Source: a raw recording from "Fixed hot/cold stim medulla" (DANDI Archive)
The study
The authors image live larval zebrafish by two-photon microscopy while the water flowing past them is warmed and cooled, and ask how neurons of the medulla (hindbrain) represent hot and cold stimuli.

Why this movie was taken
It is one of many recordings; optical planes were recorded one after another, each during its own run of the same temperature sequence. This is plane index 1 of fish 72 (5 days post fertilisation, nac -/-; Elavl3-H2B:GCaMP6s), aimed at the medulla; neighbouring regions may be in the field. It was not chosen for what it shows and may be uneventful. One grey panel: each small spot is a neuronal nucleus, brighter when its neuron is active. 171 frames, each a 6.3 s average, cover 0-1068 s, so faster events are blurred. Pixels are 0.893 µm. Contrast is fixed (gamma 0.75), with light smoothing and no motion or bleaching correction; the plane can drift, speckle is photon noise, and the view may be rotated or mirrored. Approximate temperatures: 24.8 °C at start; 19.6 by 80 s; 24.7 at 108-139 s; 29.8 by 166 s; 32.9 at 218-230 s; 31.1 by 325 s; 19.3 by 419 s; 18.7 until 498 s; 24.5 by 545 s; 31.5 at 664-733 s; 25.7 by 812 s; 18.7 at 923-970 s; 27.9 at 1010-1026 s; 25.8 by 1052 s; 28.9 at end.

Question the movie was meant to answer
Does nuclear calcium signal in this plane change with water temperature, and if so, where, when and in which direction?

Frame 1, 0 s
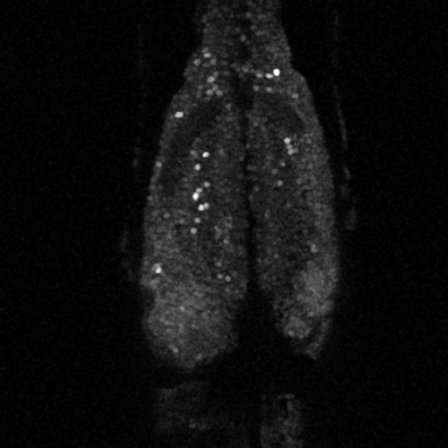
The larval medulla turns sensory input into motor commands, and the question here is how its neurons represent warm and cold water. In other larval zebrafish work, trigeminal neurons detect temperature on the head and pass it to hindbrain circuits, where some cells follow its level and others its change, in either direction, before premotor neurons adjust swimming. Here warming and cooling will drive those circuits. H2B holds GCaMP6s in the nuclei of Elavl3-expressing neurons, so it reports calcium that follows firing into the nucleus, slowly and smoothed over seconds.

The hindbrain lies as two halves beside a dark midline, its narrow end probably running caudally toward the spinal cord and its broad, nucleus-packed end probably rostral, near the cerebellum. Dark crescents in the flanks of both halves are probably neuropil, which has few nuclei to label.

At about 24.8 °C, before the first cooling, most neurons are dim. A few dozen stand out: a longitudinal string in one half, a smaller cluster in the other, and groups near the narrow end. They may be tonically active, but strong indicator expression or high resting calcium would look the same. The asymmetry could reflect a tilted plane. Only changes with temperature can tell.

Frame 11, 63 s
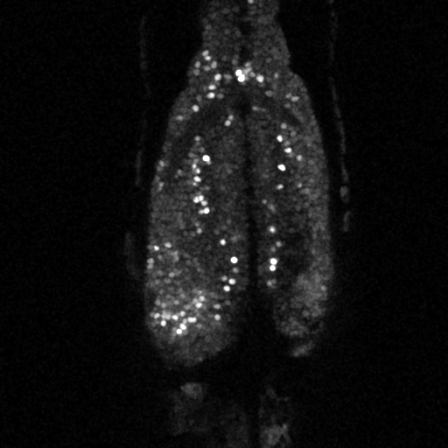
As the water cools, reaching about 21 °C by 63 s, hindbrain neurons are recruited in groups, and most strongly in the broad, probably rostral end of one half. A few nuclei there brighten by about 31 s, just after cooling begins, and dozens are lit by 63 s. Tight nuclear packing suggests cerebellar granule cells, but that is a guess. The matching lobe stays mostly dim here, yet in a deeper plane of the same fish both lobes respond to this cooling, so a tilted plane explains the asymmetry better than a one-sided response.

A medial pair in the other half rises at 19 s, before the water has cooled, fades by 31 s and is bright again from 44 s. Its first burst is therefore not a cold response; swim-related or spontaneous drive is possible. Medial neurons across the midline switch on only at 57-63 s. The longitudinal strings and the cluster near the narrow end also strengthen.

Cold can slow calcium clearance, but such selective brightening favours real recruitment. The plane shifted before 13 s, so cells appearing then are not safely responses, and the second string now visible makes the starting asymmetry partly a sampling effect.

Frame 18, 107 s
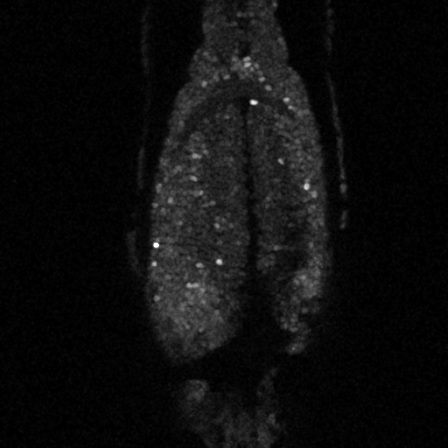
The cold-recruited neurons switch off in sequence as the water stops cooling and warms from about 19.6 °C back to 24.7 °C. The broad-end lobe peaks near 63-69 s, softens at 75-82 s and has lost most of its bright nuclei by 88 s. The strings and the cells flanking the narrow-end arch strengthen to 75-82 s and then drop, while the midline cluster beyond the arch passes its peak a little earlier. The medial rows last longest, still bright at 88 s and dark by about 101 s. One possibility is that lobe neurons follow the cooling rate and string and medial neurons the cold level, though differing inputs or calcium clearance would also give this order.

During rewarming, a few lateral neurons in both halves stand out at 94-101 s, near 22-23 °C, possibly warming-responsive cells. However, the neuropil outline and surrounding tissue change between 82 and 107 s, so the plane has moved again. Some nuclei may have left or entered it rather than changed activity. The fading at 75-88 s, with many nuclei still identifiable, is the safer evidence for falling activity.

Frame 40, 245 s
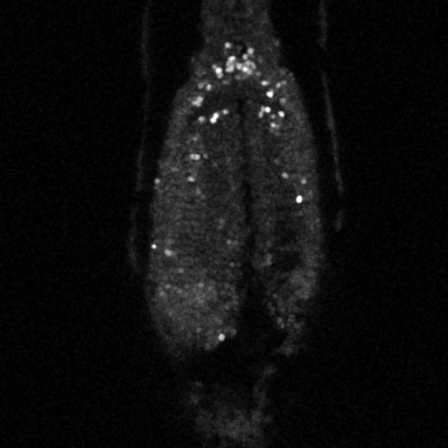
Two warming steps now recruit heat-responsive neurons around the narrow-end arch on both sides. Activity is sparse at 24.7 °C. Matched groups just inside the arch light at 163-170 s as the water nears 30 °C, weaken while it slips to 28.7 °C, and return more strongly at 207-214 s in the second step toward 33 °C. The midline cluster beyond the arch joins only then, near 31-32 °C, and cells flanking the arch build more slowly. The inner groups and cluster persist at 245 s, and following the water down and up favours a heat-level signal, though the second jump also coincides with renewed warming. A lateral neuron opposite the broad-end lobe turns on by 226 s and stays lit.

Paired medial rows behave quite differently. They flash together on both sides at 145 s, just after warming starts, and again at about 163 and 182 s, mostly within single frames; a longer burst with the strings at 207-220 s follows the second warming. Shared swim-related drive fits these synchronous pulses better than temperature itself.

Lobe neurons light briefly near 176 and 226 s, just after each warming step ends, so that region is not purely cold-responsive. The plane shifts with temperature, but symmetry and recurring nuclei favour real activity.

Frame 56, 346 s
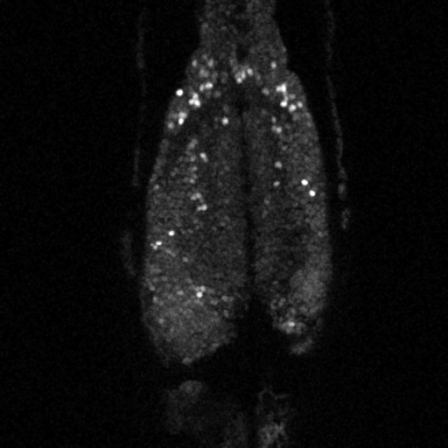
Sustained heat now holds a bilateral subset of hindbrain neurons active while the midline group loses drive. Water cools only slightly, from about 32.9 to 31.1 °C by 325 s. The midline cluster beyond the arch weakens by 295 s and only partly returns, whereas groups flanking the arch and just inside it stay lit, which fits adaptation in one population and tonic level coding in the others. Strings appear by 264-276 s, denser in one half, and hold to 314 s. The plane shifted after 245 s, so their arrival may be partly sampling.

Medial rows near the broad end pulse on both sides at once, most clearly at 251, 289, 302 and 327 s, going dark within a frame or two each time. Most of these pulses come without a temperature step, so a shared drive, perhaps swimming, is likelier than a response to the onset of cooling.

As steeper cooling begins, the string and most cells inside the arch dim by 346 s, consistent with falling heat drive, although one inner neuron beside the midline brightens. The flanking groups remain bright or strengthen, and a few broad-end neurons brighten, possibly early cooling responses. Another small plane shift leaves both readings provisional.

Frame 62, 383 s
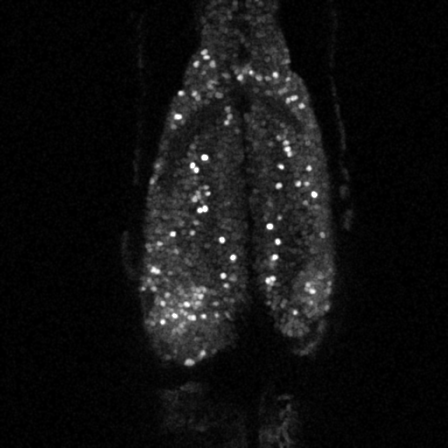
Rapid cooling shifts hindbrain activity from heat-driven to cooling-driven neurons. The groups flanking the arch lose many bright nuclei after 358 s, consistent with falling heat drive, while the broad-end lobe fills progressively from 352 s. A medial trio in the other half switches on at 358 s and stays on; partners across the midline follow only at 377-383 s. Medial neurons showed this same side-to-side order during the first cooling, so cooling drive now looks likelier for them than chance swimming.

Interpolation puts the water near 27 °C at 358 s, warmer than at the start, so falling temperature or release from heat, rather than absolute cold, probably recruits these early cells. String neurons also strengthen in both halves, reversing part of the dimming at 346 s. The opposite lobe gains a few active cells by 371-377 s, so its response is weaker and later rather than absent. Small plane shifts may explain some narrow-end changes, but the stepwise, persistent medial onsets favour real activity.

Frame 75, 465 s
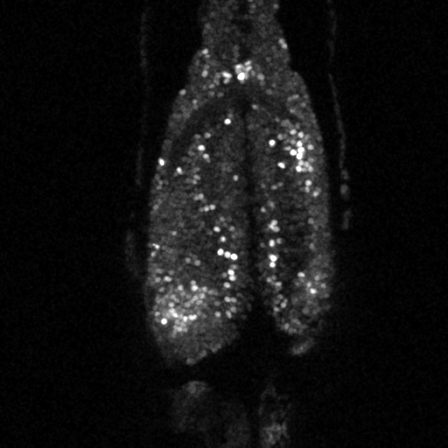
The cold network peaks as the rapid cooling ends, then part of it stays active through steady cold. Medial neurons join in sequence, extending from the few early cells at 383 s into rows beside the midline in both halves by 427 s, and the lobe opposite the main one fills late, peaking near 433 s. Overall activity is greatest at about 415-427 s, as the water reaches 19.3 °C, and falls to roughly half by 465 s; the same peak and decline occur in other planes of this fish, so drift alone cannot explain them. The rows and the broad-end lobe nevertheless keep many active cells near 18.7 °C, which favours a cold-level signal added to a response to falling temperature.

String neurons stay strong to about 421 s, then dim, probably by adaptation, while the midline cluster beyond the arch, already rising, reaches its peak near 433-440 s.

A strip of lateral neurons in the half opposite the lobe fires together at 396 s, about twenty nuclei lighting within one or two frames and fading over the next several. Its part nearest the arch lights abruptly again at 459-465 s. One burst falls during cooling and the other in steady cold, so swim-related or spontaneous drive is likelier than a thermal response.

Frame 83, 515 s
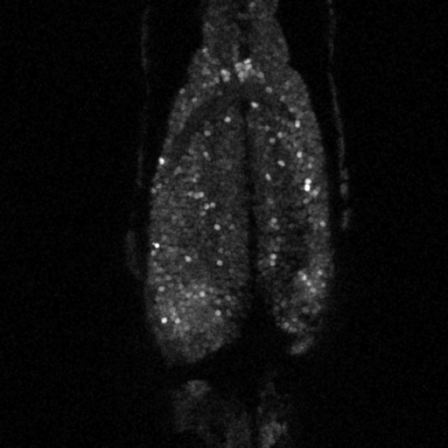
Cold-driven neurons switch off almost as soon as the water begins to warm, so absolute cold alone does not hold them active. The broad-end lobe stays lit to 496 s, then loses most of its bright nuclei by 509 s. The medial row opposite outlasts it, dropping only by 515 s. Interpolation puts the water near 21 °C then, far colder than the 27 °C or so at which this row's first cells switched on, so the direction of change probably matters alongside level. The lobe-first order repeats the first rewarming.

The medial trio on the lobe side was already dimming by 490 s, in steady cold, suggesting adaptation. The half that joined first during cooling thus also lets go last. The abrupt lateral group fades by 490 s without a temperature change, favouring a brief swim-related or spontaneous burst.

A lateral pair in the same half brightens at 509-515 s, possibly an early warming response. A small plane shift may exaggerate changes at 515 s, but the lobe's loss precedes it.

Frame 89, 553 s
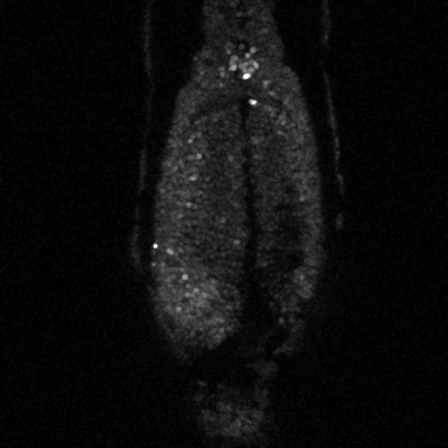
Rewarming now recruits a distinct set of lateral hindbrain neurons while the last cold-driven medial cells switch off. The lateral pair noted at 509-515 s brightens further and is joined by neighbours along the same flank, peaking near 528 s; scattered lateral neurons opposite follow, several holding to 534 s. Remaining medial row neurons are largely dark by 528 s.

Interpolation puts the water near 22 °C at this peak, close to its temperature when lateral neurons stood out at 94-101 s in the first rewarming. That repeat strengthens the idea that they respond to warming out of cold, or to release from it, rather than to absolute heat. Most fade by 547 s as the temperature nears 24.5 °C, suggesting a transient, rate-like response.

Progressive plane drift, with a dark opening appearing in the narrow-end midline by 540 s, could exaggerate that loss, though some still-identifiable cells dim in place. The drift also leaves uncertain whether the narrow-end cluster's brightening by 553 s is real recruitment.

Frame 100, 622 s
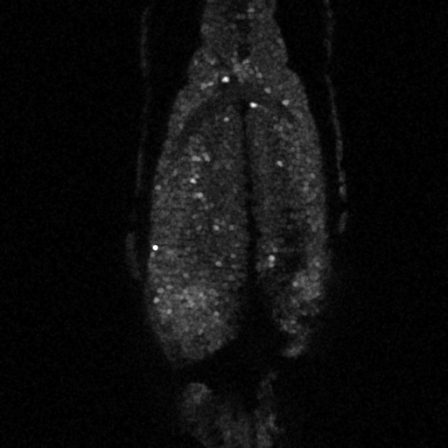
Near-constant, neutral water leaves the hindbrain mostly quiet, broken by brief bursts that temperature does not explain. The water only drifts from about 24.5 to 25.4 °C. A lateral group in the half opposite the broad-end lobe brightens by 584-591 s, peaks near 597 s and is dark by 609 s. Medial neurons on both sides of the midline near the broad end then light together at 609 s; by 622 s those on the lobe side are dark and their partners are fading. Little plane movement accompanies this second burst, so it is probably real.

The medial neurons are the same kind of paired, synchronous pulse seen in heat, but now with no warming under way. That strengthens a shared swim-related or spontaneous drive and weakens a heat threshold for these cells.

String neurons on the lobe side appear gradually from about 590 s and are still visible at 622 s. A similar string was lit at the start, also near 25 °C, so this may be tonic activity returning to the plane rather than a heat response. The narrow-end cluster stays bright to 578 s, supporting real recruitment, but its disappearance by 591 s coincides with a plane shift and cannot be read as switching off.

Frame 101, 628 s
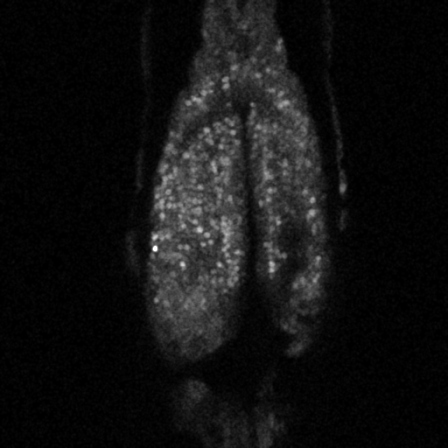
A large, near-synchronous recruitment sweeps the hindbrain within one 6.3 s frame, just as the water starts to warm again. At 622 s only scattered neurons were lit, near 25.5 °C. By 628 s hundreds stand out on both sides: rows flanking the midline, cells along both flanks and groups on either side of the arched neuropil. The broad-end lobe does not join and looks slightly dimmer, so this is not a uniform gain in brightness.

Warming begins at about 629 s, so the change itself, not a heat level, is the likely trigger. A vigorous swim or struggle set off by the start of warming could drive many hindbrain neurons together and also move the head. Nuclei and the midline tip are smeared and the tissue is displaced by a few micrometres, which fits movement. In a deeper plane of this fish, recorded in its own run, similar lobe-sparing surges with smearing also occurred at the start of a warming, so a plane jump alone is an unlikely cause. Movement still means that some newly visible nuclei, and the apparent loss of the lobe-side string, may be sampling. A swim was not recorded, so the motor reading remains inferred.

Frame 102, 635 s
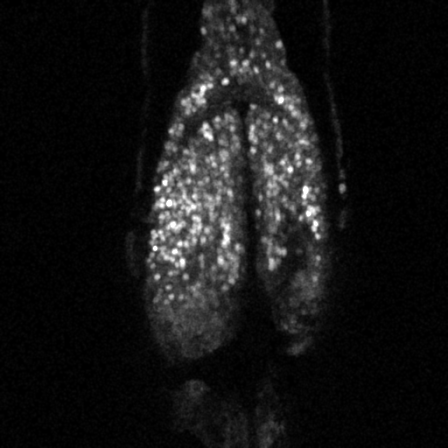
Hindbrain recruitment deepens within one more 6.3 s frame, becoming the broadest activity so far. Neurons along both flanks brighten strongly, as do groups on either side of the arch and cells beyond it at the narrow end. The tissue outline shifts only slightly, and several flank and medial groups visible at 628 s brighten further, so a plane jump alone does not explain the surge. Slow nuclear calcium entry could make one burst of firing keep climbing across two frames.

The cold-recruited broad-end lobe stays dim, apart from cells at its edge, and the matching end opposite fades slightly, so the drive is selective. The water has warmed by only about 1 °C, to roughly 26.5 °C, and cells that respond to heat, to cold and to neither light together. That argues against heat level and for a shared drive at the start of warming, probably a swim or struggle that recruits premotor and arousal circuits together. The arch and nearby neuropil have sharpened as movement eases, so some newly visible cells there may reflect a small plane shift.

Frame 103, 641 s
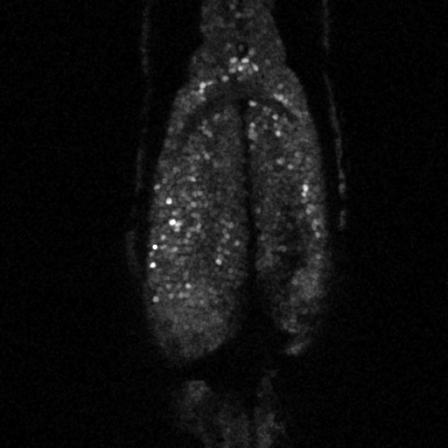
The broad recruitment ends within one 6.3 s frame, leaving a sparse set of active neurons. Flank neurons still recognisable on the side opposite the broad-end lobe dim in place, and the typical surge nucleus keeps only about a tenth of its added brightness, which fits a brief shared burst whose drive has stopped. That fall is faster than after several other bursts in this plane, and the tissue has slid a few micrometres, so lost nuclei may contribute. Yet the comparable surges in a deeper plane of this fish also collapsed to under a fifth in one frame, so a short burst followed by calcium clearance explains much of it.

The narrow-end midline opening, hidden during the surge, is visible again, showing that the plane has moved and settled near its earlier layer. The midline cluster beyond the arch remains bright, as do a few cells beside the arch and along the flanks. At about 27.5 °C and warming, these could be residual burst signal or early heat responses; single-cell identity is uncertain.

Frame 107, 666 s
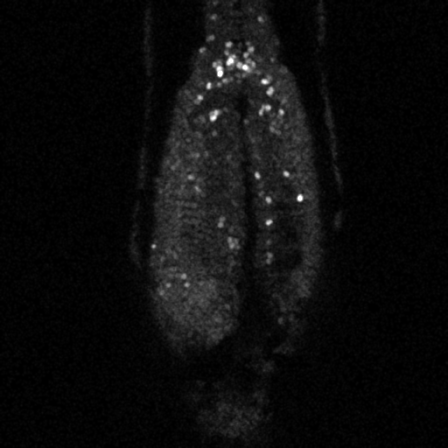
Heat now recruits the narrow-end hindbrain again, in much the same order as in the first hot period. Matched groups just inside the arch build on both sides from 653 s, near 29.5 °C, joined by cells flanking it. The midline cluster beyond the arch fades after the surge to its lowest at 653 s, recovers at 660 s and jumps by 666 s, so what it carried at 641 s was residual burst signal rather than sustained heat drive. Water is reaching about 31 °C, close to where that cluster first surged, which favours a heat threshold or level over chance swimming.

A row of medial neurons opposite the broad-end lobe emerges at 653 s, brightest at its broad end; that part fades by 666 s as cells nearer the narrow end light up. Partners on the lobe side respond weakly. A lateral neuron beside the row turns on at 653 s and stays on, as one at a similar place did in the first heat. Lobe-side flank neurons left from the surge fade progressively, consistent with their burst ending and calcium clearing. The lobe itself recruits few cells.

The plane drifts throughout, reshaping the arch and neuropil, so some arrivals and losses may be sampling; recurrence in both heat periods is the safer evidence.

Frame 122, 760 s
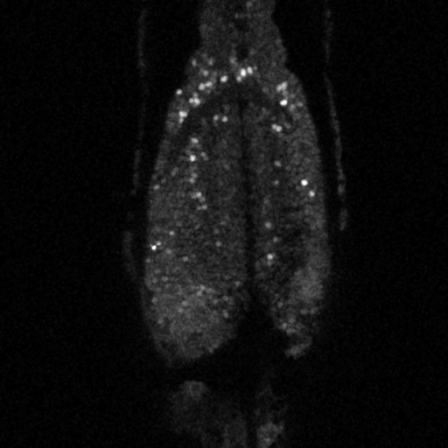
Sustained heat keeps narrow-end hindbrain neurons active, then early cooling releases some populations before others. The midline cluster beyond the arch stays strong through 729 s, with water near 31.5 °C, and drops by 741 s as cooling starts. This fits heat-level coding better than the adaptation suggested in the first hot period. Groups inside the arch weaken by 760 s, when interpolation puts the water near 29.5 °C, whereas those flanking it persist or strengthen, as they did when the first heat ended.

The lobe-side string emerges by 697 s, peaks around 716-729 s and then partly fades, repeating its delayed recruitment in heat. Paired medial rows toward the broad end are bright at 716-729 s and largely dark by 741 s. Their onset precedes cooling, so cooling onset is a less likely trigger; a shared swim-related drive remains possible.

A lateral neuron opposite the lobe brightens by 741 s and a neighbour by 760 s, perhaps early cooling responses. Plane shifts around 716 s and after 729 s, when the arch deepens, leave some arrivals and the cluster's loss provisional.

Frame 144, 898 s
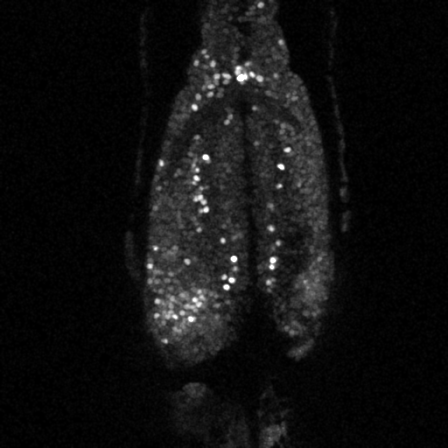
Cooling now recruits the cold-driven network in two steps, weakly at first and then strongly. As the water falls toward 25.7 °C, a few lobe neurons light at 792-817 s, the lobe-side string peaks near 810 s, and medial neurons opposite the lobe flash at 810 and 829 s. Heat-associated groups flanking the arch and lateral cells opposite the lobe persist to 804 s, near 26 °C, then largely fade by 823 s. When cooling nearly stops, from 812 to 867 s, the string and lobe subside although the water stays near 25 °C, which points to a response to falling temperature.

Renewed cooling then fills the network. Medial neurons opposite the lobe build from about 848 s, whereas their lobe-side partners stay dark through 873 s and switch on at 879-886 s, the third repeat of this side order. The lobe fills from 879 s and both strings intensify in place by 898 s, with anatomy fairly stable. The water is then at about 23 falling to 21.6 °C, close to where the first cooling lit the lobe. The faster second cooling began recruiting it near 27 °C, so cooling rate and cold level probably combine.

The midline cluster beyond the arch also surges at 879 s, so my heat-level reading at 760 s was too narrow: it responds at both extremes, or hot and cold cells intermingle there.

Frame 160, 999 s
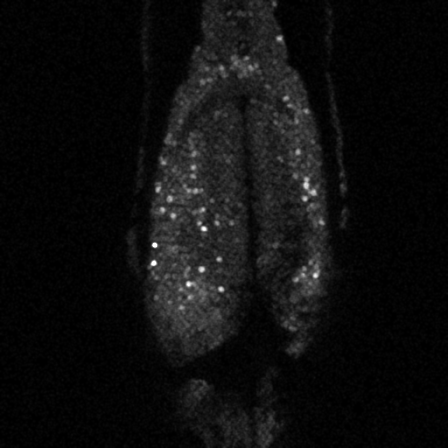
The cold-driven network peaks as cooling ends, adapts unevenly in steady cold, then gives way to warming-responsive flank neurons. Both strings, the paired medial rows and the broad-end lobe strengthen to about 930 s, as the water approaches 19 °C. The strings then fade by 961-967 s without a temperature change, repeating their decline in the previous cold period and favouring adaptation. Lobe cells stay strong to about 961 s but soften by 967 s, before rewarming.

With the anatomy still recognisable at 980 s, near 21 °C, the lobe and medial rows dim further. The row opposite the lobe now weakens first, already by 961 s, so my idea at 515 s that the first side to join releases last does not hold.

Lateral neurons opposite the lobe brighten from 980-986 s, peak near 993 s at about 24 °C and are already fading at 999 s, alongside flank cells on the lobe side. The two earlier recruitments on leaving cold came at 22-23 °C, so this third one strengthens the warming-or-release reading. A plane shift after 980 s probably exaggerates the cold network's disappearance.

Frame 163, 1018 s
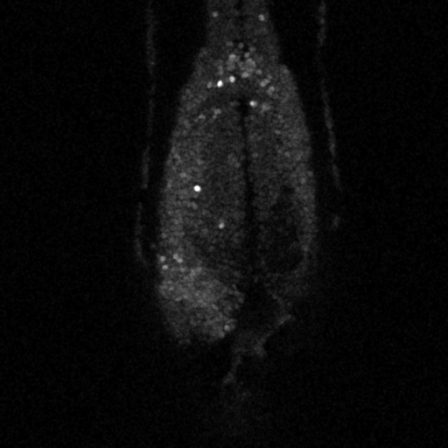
Continued warming shifts hindbrain activity from flank neurons back to the heat-associated groups around the arch. Flank and medial cells lit at 999 s fade sharply by 1005 s; in a lateral pair, one neuron dims while its neighbour stays bright until 1011 s. That uneven loss, near 25-27 °C, matches the earlier fading close to 24.5 °C and fits a transient response to warming or release from cold.

Small groups just inside the arch appear on both sides by 1005-1011 s, and a few neurons beside it brighten strongly by 1018 s, with water steady near 27.9 °C. Similar groups emerged during steep warming to about 30 °C, so warming rate may add to heat level. A single neuron midway along one half brightens steeply between 1011 and 1018 s.

The plane drifts throughout: the tissue narrows, flank neuropil expands and one broad end largely disappears. Much of the flank loss after 1005 s, and some arrivals near the arch, are therefore probably sampling.

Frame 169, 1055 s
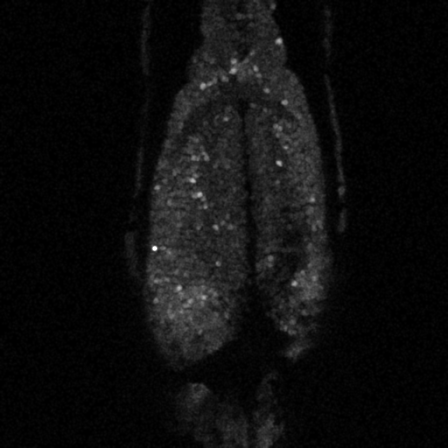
A small cooling step, from about 27.9 °C to 25.8 °C, releases some heat-associated hindbrain neurons while other groups appear. With the water still warm, neurons beside and just inside the arch stay bright to 1030 s and the midline cluster beyond gains active cells. Most then dim by 1037 s, as does the single midway neuron, which held its signal through 1030 s. This near-joint decline fits falling heat drive, although the plane was beginning to move.

From 1043 s, strings emerge in both halves and fill in by 1055 s, and a few lobe cells brighten. These could be early cooling responses, as in the second cooling, but the missing broad end returns over the same frames, so sampling explains many arrivals. A neuron at the edge of one flank reappears from 1037 s and is bright by 1049 s. The same nucleus has been lit in hot, cold and neutral water for much of the recording and was lost only when the plane moved at 1011-1036 s, so it is returning to view rather than being recruited. Part of the midline cluster stays bright to 1049 s; its loss by 1055 s accompanies renewed drift.

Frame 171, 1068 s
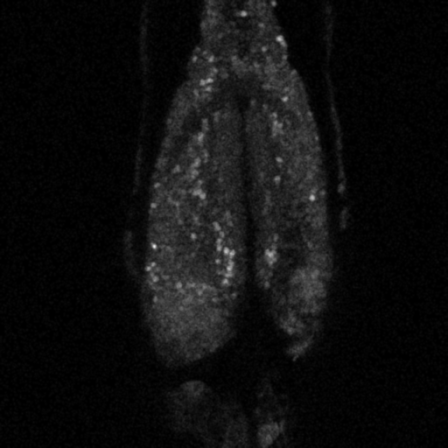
Renewed warming, from about 26.4 to 28.9 °C, recruits paired medial hindbrain neurons near the broad end. On one side a faint group brightens in place through 1062 s and is strong by 1068 s. Across the midline, the nearer-narrow-end cells of a row lead at 1062 s, and the rest join within one frame. Similar paired rows lit within seconds of two earlier warming onsets (145 and 207-214 s) and in the surge at 628-635 s, and the nuclei look slightly smeared, so a swim or struggle prompted by warming is the likeliest drive. These rows also flashed near 25 °C without warming, at 609 s, and fire steadily during cooling, so intermingled cell types remain possible.

The few active lobe cells fade on both sides, consistent with early cooling responses ending. The flank-edge neuron dims by 1062 s as the plane shifts, probably slipping partly out of focus. Cells beside the arch brighten by 1068 s, as in earlier heat, though the plane is still drifting there.

Overall, this plane does follow temperature: cold and heat recruit partly distinct, partly overlapping groups, some adapting or favouring change. Drift leaves single-cell tuning unresolved.

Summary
Hindbrain circuits probably receive head temperature signals through trigeminal pathways and turn them into changing motor drive. Here nuclear GCaMP6s shows neuron groups joining and leaving as the water changes.

- Start (0 s): few neurons stand out, mainly a string in one half and cells near the narrow end.
- Cooling (63, 383 and 898-930 s): the broad-end lobe, medial rows and both strings fill. Activity peaks as cooling ends and declines in steady cold, with the strings dimming first (after about 421 and 930 s), suggesting adaptation.
- Leaving cold (94-101, 509-528 and 980-999 s): this network fades, lobe early in the first two, and lateral flank neurons light briefly.
- Heat (163-245 and 653-729 s): groups around the narrow-end arch are recruited; those flanking it outlast early cooling (346 and 760 s). Paired medial rows flash repeatedly and together.
- Surge (628-635 s): as warming begins near 25.5 °C, activity sweeps both halves but spares the lobe, ending by 641 s. A swim or struggle probably drove it and moved the tissue.
- End (1068 s): paired medial rows light during renewed warming.

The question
The movie answers it largely at population level: nuclear calcium does change with temperature. Increases during cooling are clearest in the broad-end lobe, repeated in three coolings (63, 383 and 898 s) with losses on rewarming. The same three cooling peaks appear in three other planes of this fish and in another fish. Heat raises activity around the narrow-end arch (163-245, 666 and 760 s), following the water up and down in the first two warming steps. Other groups respond in both: strings, medial rows and the midline cluster beyond the arch. Lateral neurons favour warming out of cold. Level, rate and adaptation seem to combine, but one sequence cannot separate them. The plane itself drifts with temperature, so drift is not random noise: it can mimic or hide responses at exactly the times of interest. With unmeasured behaviour, this leaves single-cell tuning unresolved, and cells that are suppressed cannot be told reliably from cells that leave the plane.

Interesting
1. The start of warming can trigger a brief, near hindbrain-wide burst. The surge here began within a frame of the water turning warmer, with smearing and displacement of the tissue. A deeper plane of this fish showed similar lobe-sparing surges at two warming onsets, so temperature change, rather than heat level, may provoke a struggle. It does not follow every warming. Confidence: moderate for the burst, low for its motor cause. Test: repeated small warming steps with tail tracking.

2. Medial rows switch between modes. In neutral and hot water they flash in synchronous pairs, usually for one or two frames; in cooling they fire steadily, and the side opposite the lobe led in all three coolings by roughly 15-30 s. Pulses could be swims, and steady firing thermal drive; a tilted plane could produce the side order. Confidence: moderate for the two modes, low for the side order. Test: volumetric imaging across fish, with tail tracking and cooling of one side.

3. The cold network shows history dependence. During fast cooling its first cells join near 27 °C, yet it weakens in steady cold and little remains by about 21 °C on rewarming. It also subsided when cooling paused near 25 °C (812-867 s). It may combine falling temperature with cold level, helping fish detect worsening conditions. Confidence: fairly high for the population, low for single cells. Test: motion-corrected imaging during ramps of several speeds with matched holds.

4. Lateral flank neurons light transiently in all three exits from cold, each time near 22-24 °C. They may signal warming or relief from cold. Some also fire in bursts at other times (396, 465 and 597 s). Confidence: moderate, weakest for the first and third because of drift. Test: equal warming steps from cold and neutral baselines, then silencing these cells while measuring swimming.

